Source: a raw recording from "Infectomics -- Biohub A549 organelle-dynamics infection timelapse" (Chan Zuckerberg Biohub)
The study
Live A549 human lung adenocarcinoma cells carrying fluorescent organelle reporters are filmed in 3D over time on Mantis, a label-free and light-sheet microscope, with or without flavivirus. The collection was made to record organelle dynamics during infection. With this marker there are six Zika fields (well C2) and six uninfected fields (well C1).

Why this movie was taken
It is one Zika virus field (MOI 5, well C2), not chosen for what it shows. Top panel: fluorescence, green = G3BP1 (a cytosolic protein that can gather in stress granules), magenta = mCherry viral infection sensor. From general knowledge, not the record, such sensors are anchored in the endoplasmic reticulum and move into the nucleus once cut by the viral protease. Bottom panel: label-free phase of the same field, one plane. 66 frames, 10 min apart, from 3 h to 13.83 h after infection, taking the archive's time as that of the first frame; 0.187 µm per pixel. Fluorescence is a projection that may not span the whole cell depth, at gamma 0.7 and fixed contrast; the brightest parts can saturate. Bleaching, drift and focus are uncorrected. Fields of one well may overlap.

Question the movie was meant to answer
Do the distributions of G3BP1 and the sensor, and the cells' shape, change over these hours, and if so when and in which cells?

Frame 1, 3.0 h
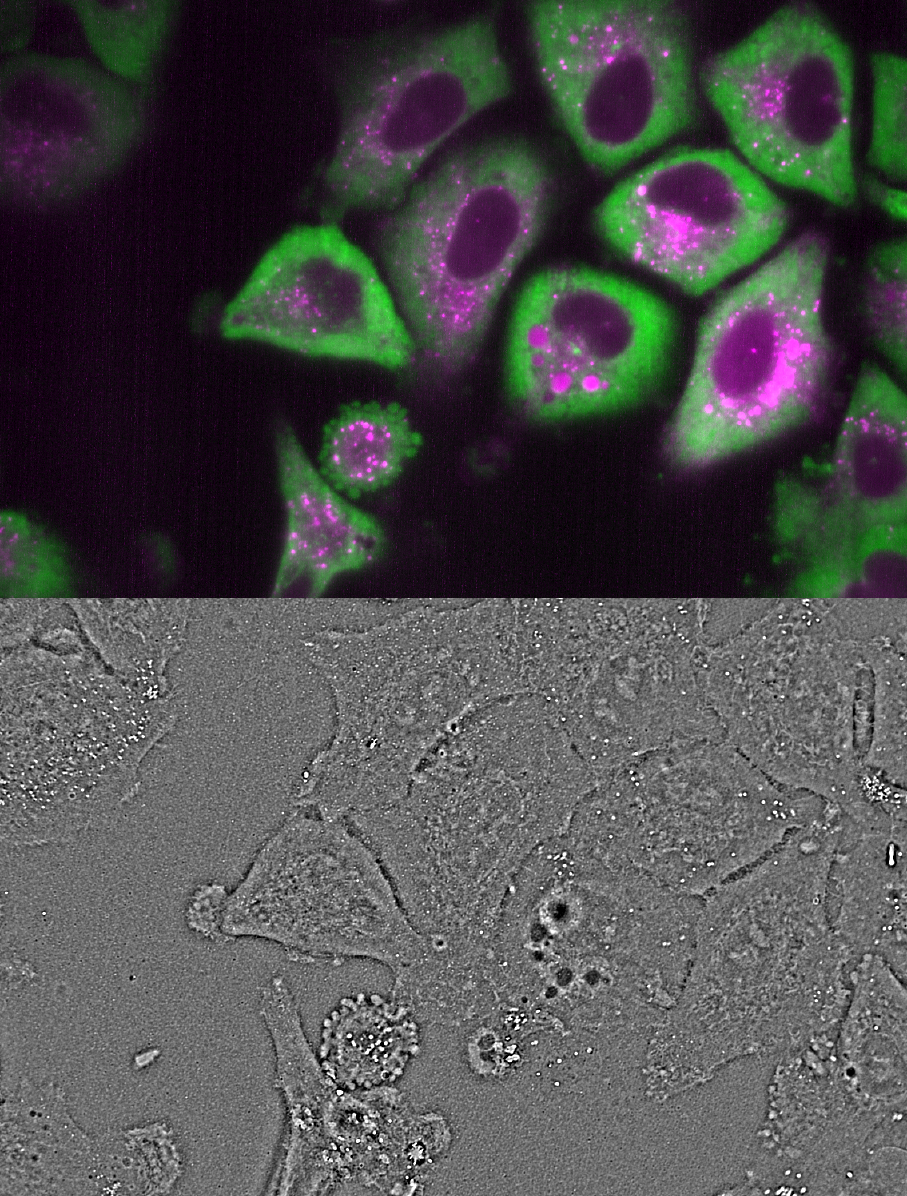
These are A549 lung epithelial cells early in a Zika infection. Zika translates its genome at the endoplasmic reticulum as a single polyprotein, which the viral protease NS2B-NS3 helps cut. If the sensor works as such sensors generally do, that protease would free mCherry from the ER to enter the nucleus, so a rising nuclear signal would report viral translation cell by cell. G3BP1 is an RNA-binding protein that normally disperses through the cytosol and condenses with stalled mRNAs into stress granules when translation initiation is blocked; in other work, flaviviruses often suppress this.

At 3 h, G3BP1 is smooth in the cytoplasm and excluded from nuclei, so no cell shows an obvious stress-granule response; one vacuolated cell has a single small G3BP1 spot beside its nucleus. The sensor lies mostly in perinuclear puncta rather than a clear ER network, probably partly mCherry accumulating in lysosomes, which it survives well. In the vacuolated cell it fills large round bodies that match dark vacuoles in phase. Nuclei hold a faint sensor signal, strongest in the cell with the most sensor overall, so expression level could explain it and only a later rise would indicate cleavage. Most cells are spread and in contact, but one is already rounded and covered in blebs, too early to attribute to the virus.

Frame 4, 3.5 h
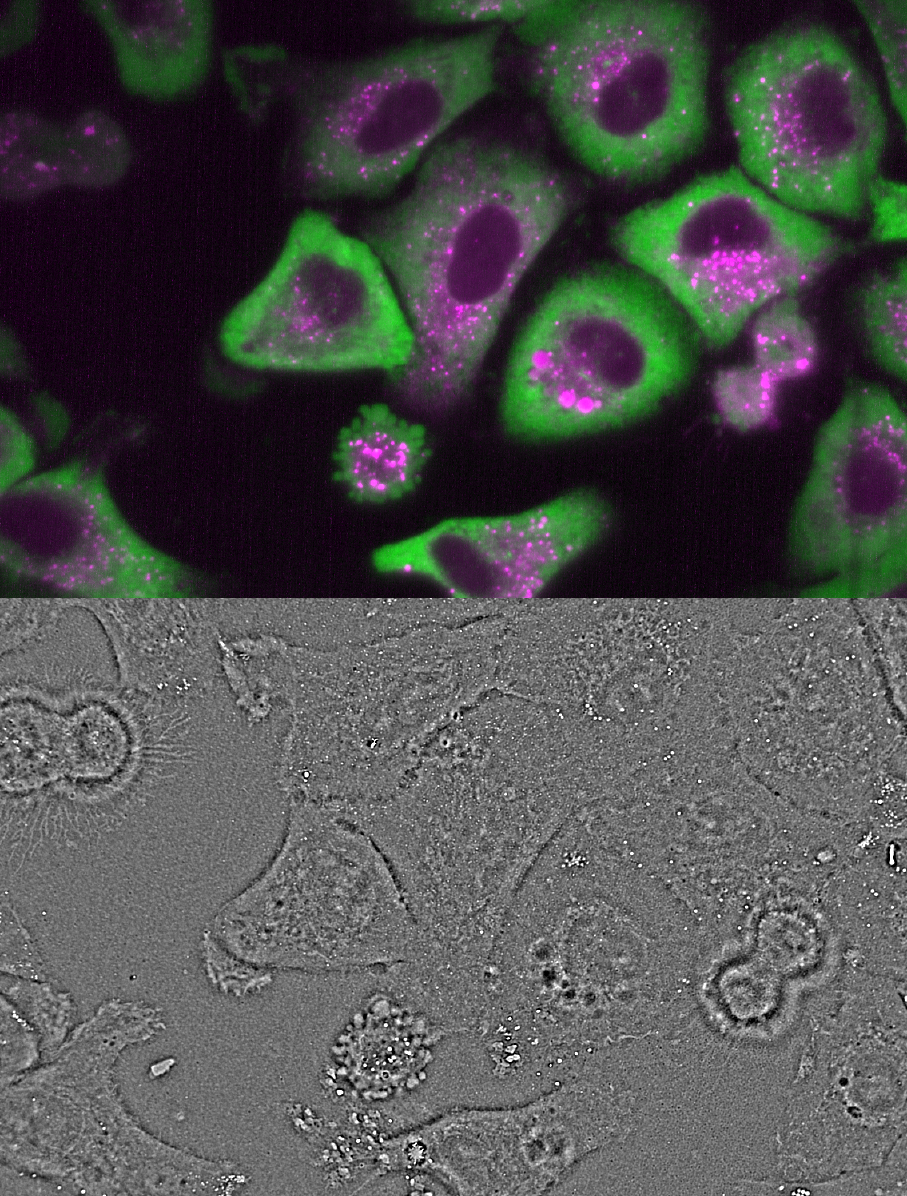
Two cells go through division, so the largest shape changes here are cell-cycle events, not an evident viral effect. The cell that had the most sensor still has an intact nucleus at 3.2 h. By 3.3 h it has pulled in its edges and its bright nuclear compartment is gone, which fits nuclear envelope breakdown, and by 3.5 h it is pinched into two rounded lobes. The low-expressing cell at the opposite side of the field rounds up and cleaves too, leaving radial retraction fibres that probably mark its former attachments. The sensor puncta are shared between both halves. Open mitosis mixes nuclear and cytoplasmic proteins, so any nuclear sensor signal must be read afresh in the daughters.

The other cells show no sustained nuclear sensor rise and no G3BP1 granules; the single G3BP1 spot in the vacuolated cell is no longer visible, though it may have left the imaged depth. The blebbed cell stays rounded, while its neighbour keeps migrating, elongating and changing direction.

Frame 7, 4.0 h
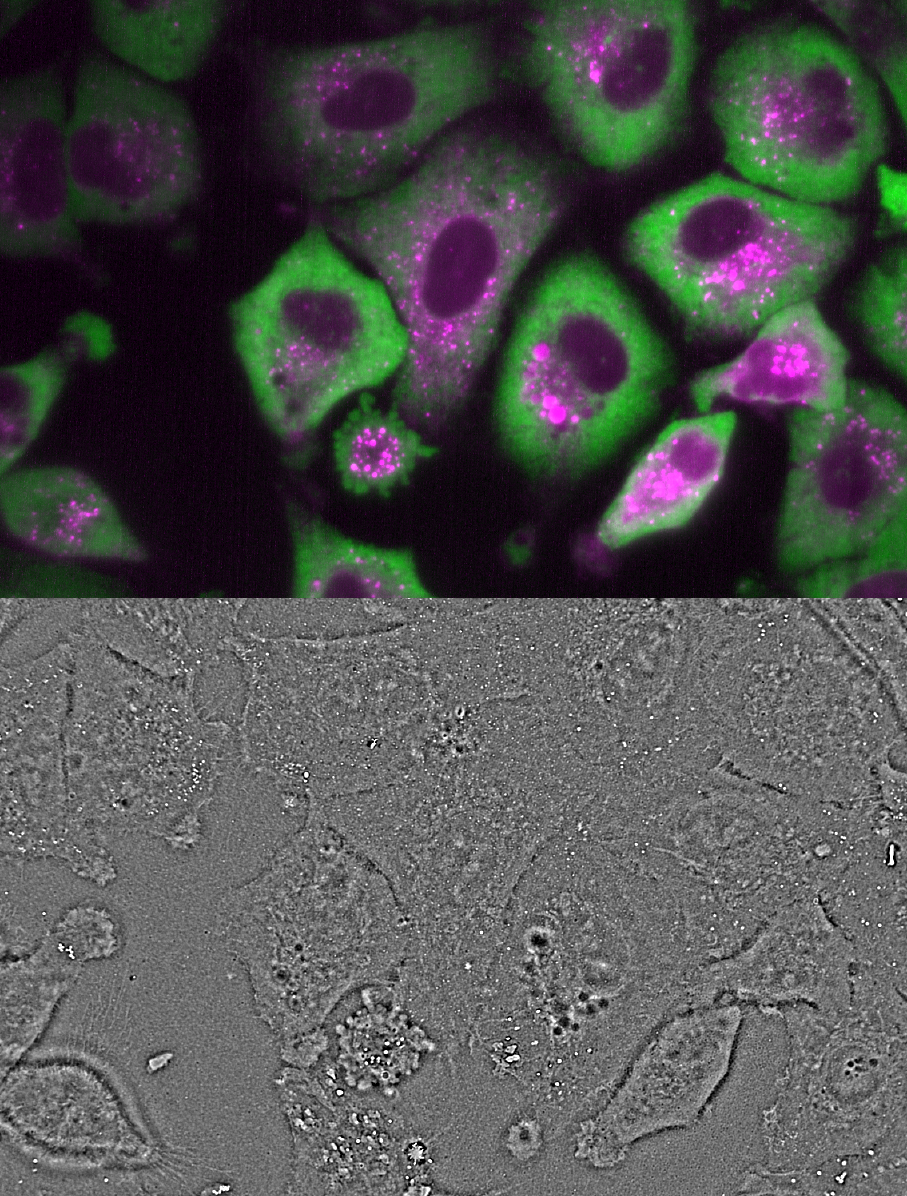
Both daughter pairs leave mitosis and rebuild interphase architecture within about half an hour. By 3.7 h their nuclei exclude G3BP1 again, a thin bridge joins the high-sensor sisters, and by 4.0 h all four daughters have flattened. The high-sensor sisters keep brighter nuclear sensor than most neighbours, but their mother was already bright there and mitosis mixed the compartments, so this does not show new viral cleavage.

A third cell, beside the open area at the lower left, probably enters mitosis: between 3.8 and 4.0 h it contracts sharply, leaves retraction fibres and loses its visible nuclear outline.

The vacuolated cell gains dark vacuoles in phase, and at 3.8 h some beside its nucleus lack both sensor and G3BP1. This refines the first note: not all vacuoles hold sensor. The empty ones may be macropinosomes or swollen endosomes that have not fused with mCherry-laden lysosomes. No cell forms clear G3BP1 granules, and the blebbed cell stays rounded.

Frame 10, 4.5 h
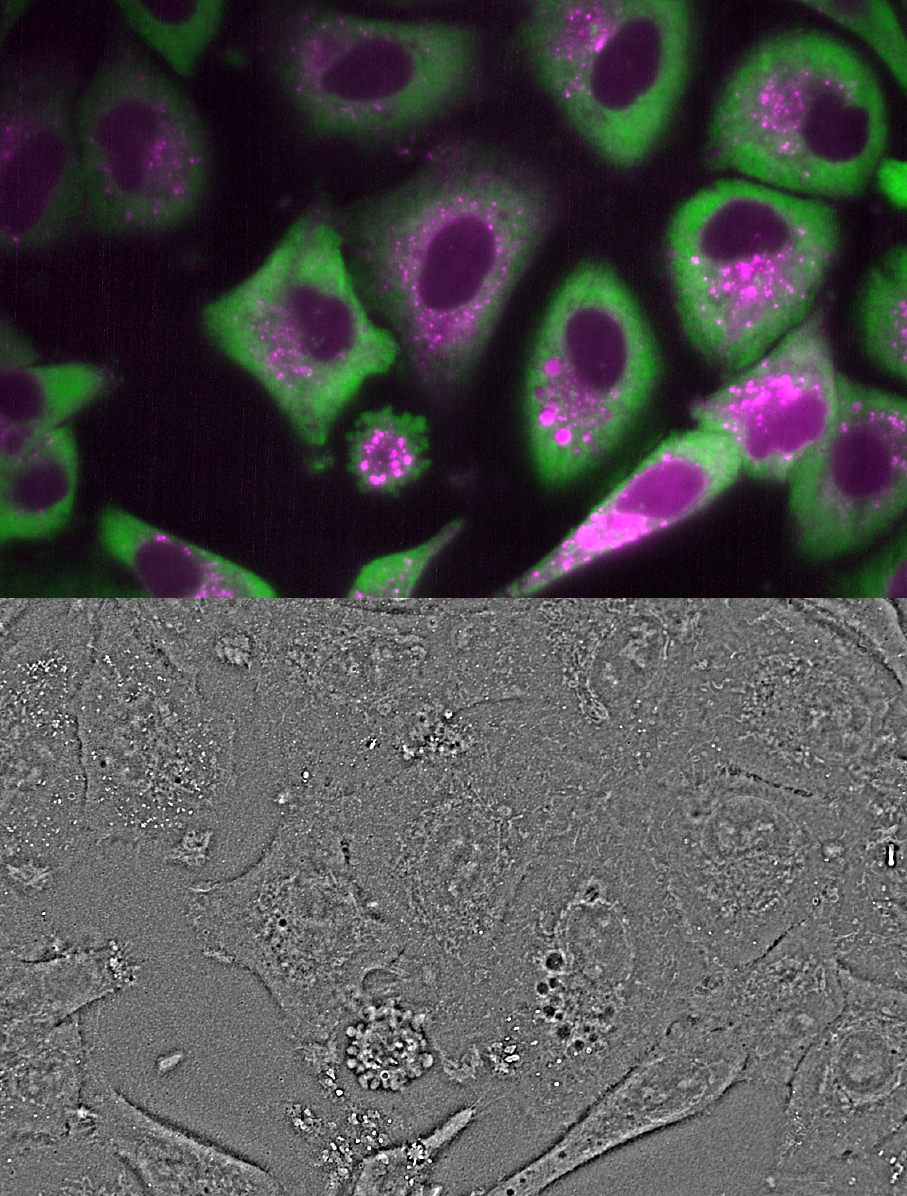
The newly divided high-sensor sisters keep spreading and polarising. The lower one stretches into a long spindle with a tapering process pointing away from its sister, and its nucleus enlarges, as expected early in G1. Its nuclear sensor brightens modestly, but post-mitotic import of soluble mCherry or a change in imaged depth could explain this. Cleavage is not established, because its non-dividing neighbours show no matching rise.

The contracted cell at the lower left completes its division. By 4.2 h it has pinched in two, one half lying at the field edge, with no nucleus yet visible in the other. By 4.3 h both daughters have G3BP1-excluding nuclei and a refractile bridge still joins them, and by 4.5 h they are flattening apart. This is a third early division, so the cell cycle is running normally here.

The vacuolated cell retains its three large sensor-filled bodies beside a row of dark vacuoles, which suggests a persistent endolysosomal state. G3BP1 stays diffuse and granule-free in the cells. Several G3BP1 footprints look narrower, but a shift in imaged depth away from thin cell margins could contribute.

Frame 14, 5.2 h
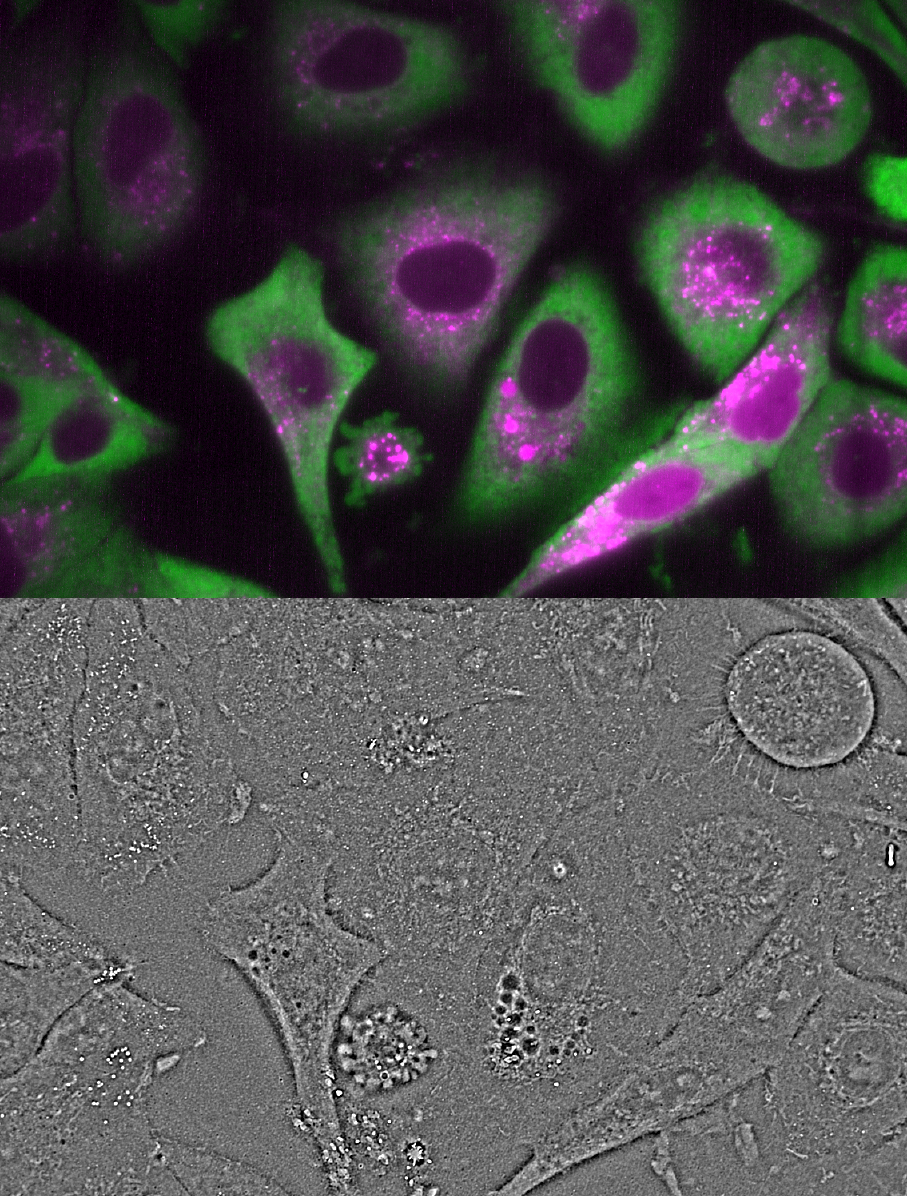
The cell at the upper right enters mitosis, the fastest change here. It is still spread with a visible nucleus at 5.0 h. By 5.2 h it has become a smooth sphere with retraction fibres, and G3BP1 extends through the former nuclear region, which fits nuclear envelope breakdown. Its smooth edge sets it apart from the persistently blebbed cell, so cycling continues despite viral exposure.

The vacuolated cell clarifies its vesicle traffic. Two vacuoles empty of G3BP1 and sensor appear near its margin at 4.7 h, approach the sensor-filled bodies by 4.8 h, and look smaller and less empty by 5.0 h. Inward-moving macropinosomes meeting lysosomes would explain this, although fusion is not resolved.

The angular neighbour extends a long process past the blebbed cell. The lower high-sensor sister's nucleus brightens slightly further, still compatible with post-mitotic import; non-dividing cells show no clear nuclear rise, and G3BP1 remains granule-free.

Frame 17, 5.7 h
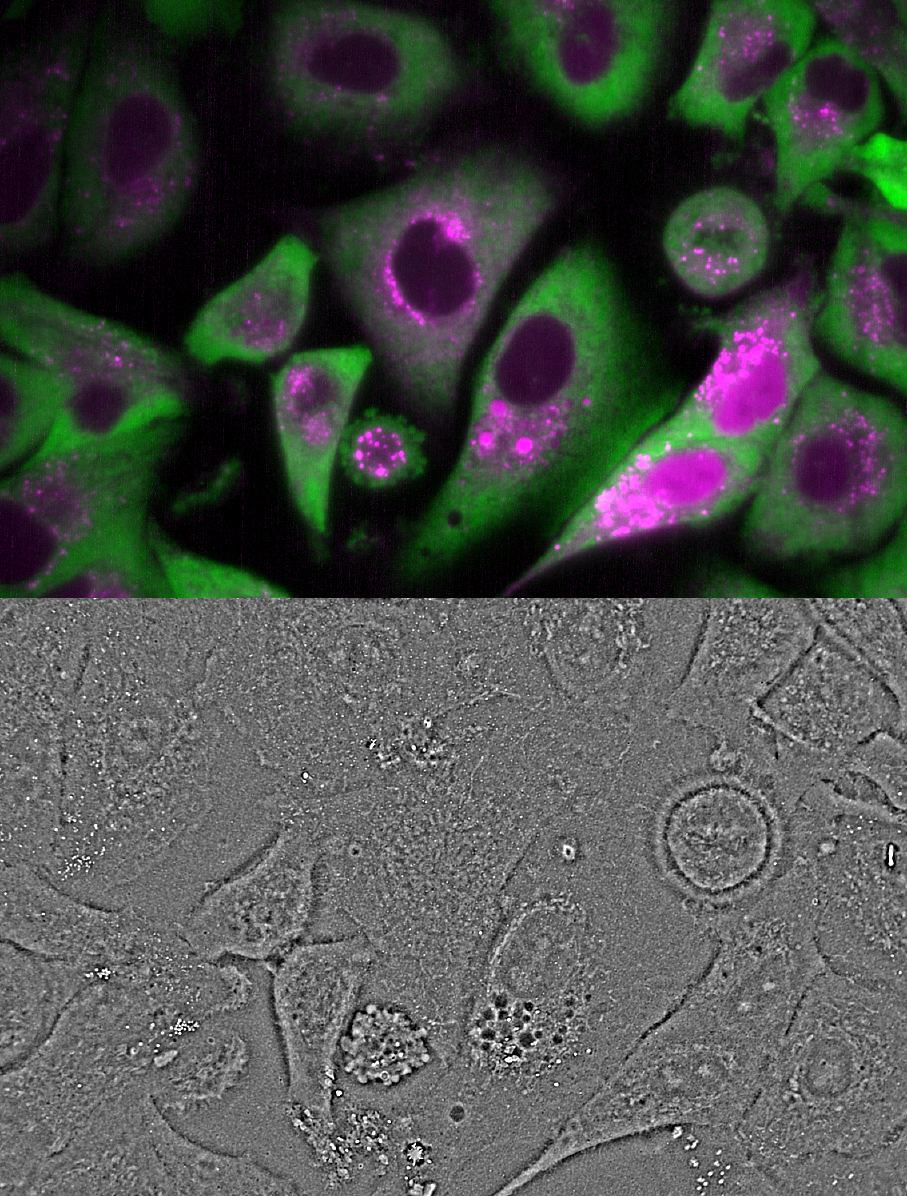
The culture is in a burst of division, so entry into mitosis explains the largest shape changes, with no sign of infection arresting the cycle. The upper-right sphere cleaves by 5.3 h, and by 5.7 h its daughters have flattened with nuclei that exclude G3BP1 again. The angular cell is still spread at 5.3 h, rounds up by 5.5 h and has become two daughters by 5.7 h. Human mitosis usually takes most of an hour, so the true frame interval may exceed 10 min. The cell above the high-sensor sisters then rounds up; a central bar in phase, where G3BP1 is reduced, is probably its metaphase chromosomes.

In the undivided central cell, sensor puncta gather against one side of the nucleus at 5.7 h, perhaps lysosomes clustering near the centrosome. Its nucleus stays dark, which argues against strong sensor cleavage. Both high-sensor sisters' nuclei brighten further, but recent mitosis still confounds this. The vacuolated cell gains a sensor- and G3BP1-free vacuole near its margin, consistent with a new macropinosome. G3BP1 remains granule-free.

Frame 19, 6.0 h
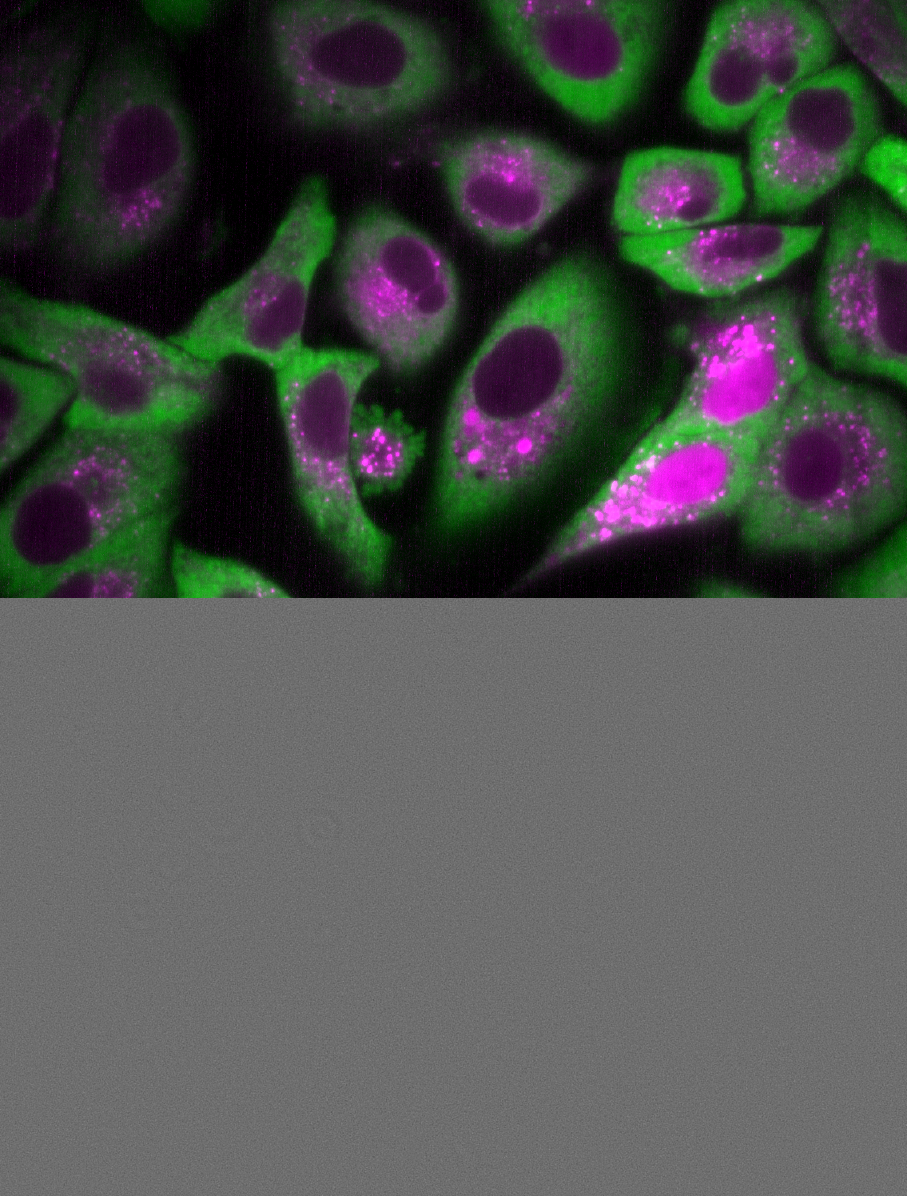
The central cell completes division, and the metaphase sphere above the high-sensor sisters separates too. The central cell is still spread with an intact nucleus at 5.7 h, yet by 5.8 h it is two ruffled daughters with irregular, reforming nuclei, and by 6.0 h both have smooth, G3BP1-excluding nuclei, one bilobed. A whole mitosis between two frames again suggests that the true interval exceeds 10 min; uninfected cells in this experiment divide just as fast, so infection is not the reason. The puncta I placed near the centrosome may have been gathering before mitosis.

The central daughters' nuclei stay low in sensor, so mitosis alone does not produce a bright nucleus. The high-sensor sisters' nuclei keep brightening, nearly doubling since 4.5 h while an undivided neighbour stays flat. Cleavage or simply higher expression could explain that.

The vacuolated cell's margin vacuole gives way to smaller ones nearer the sensor bodies, consistent with inward macropinosome traffic, and its trailing end retracts. G3BP1 stays granule-free. Phase is blank at 6.0 h, so shape there rests on fluorescence.

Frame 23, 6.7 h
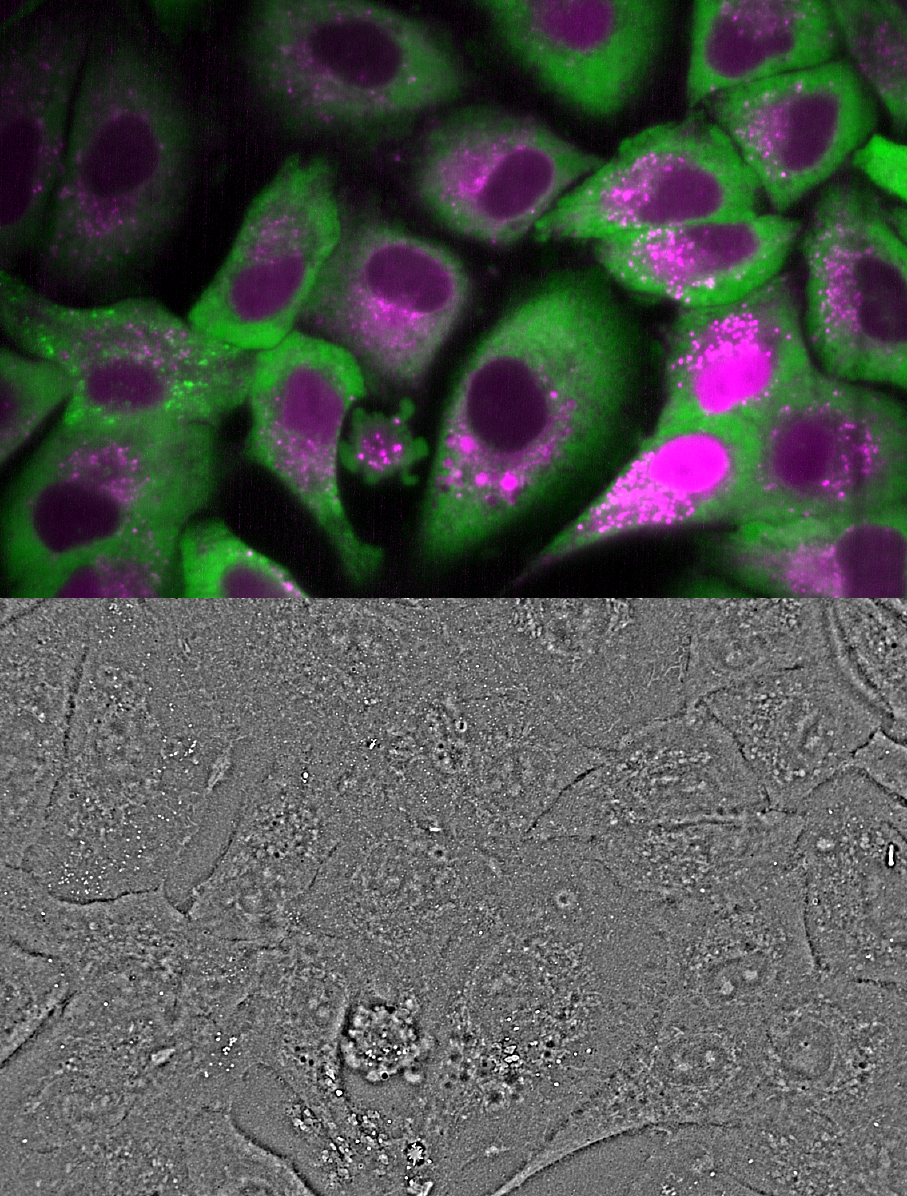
One cell at the left of the field now assembles the first clear, widespread G3BP1 granules. Its G3BP1 is essentially diffuse through 6.5 h, then by 6.7 h many small bright foci fill the cytoplasm, so condensation took no more than about one frame interval. These are probably stress granules, formed when blocked initiation releases mRNAs from ribosomes. Viral double-stranded RNA activating PKR could cause this, but so could another stress. The cell stays spread and its nucleus stays low in sensor, so the frames do not tie the response to viral protease activity. Its neighbours remain granule-free.

Both high-sensor sisters' nuclei brighten until they saturate at about 6.5 h, so any later rise in them would be hidden. A rise lasting hours after division makes post-mitotic import alone less convincing and cleavage more plausible, though continued expression could contribute.

The newest daughters, above these sisters, spread as their nuclei become smoother, and the bilobed central daughter nucleus now appears as a single oval, consistent with normal G1 recovery.

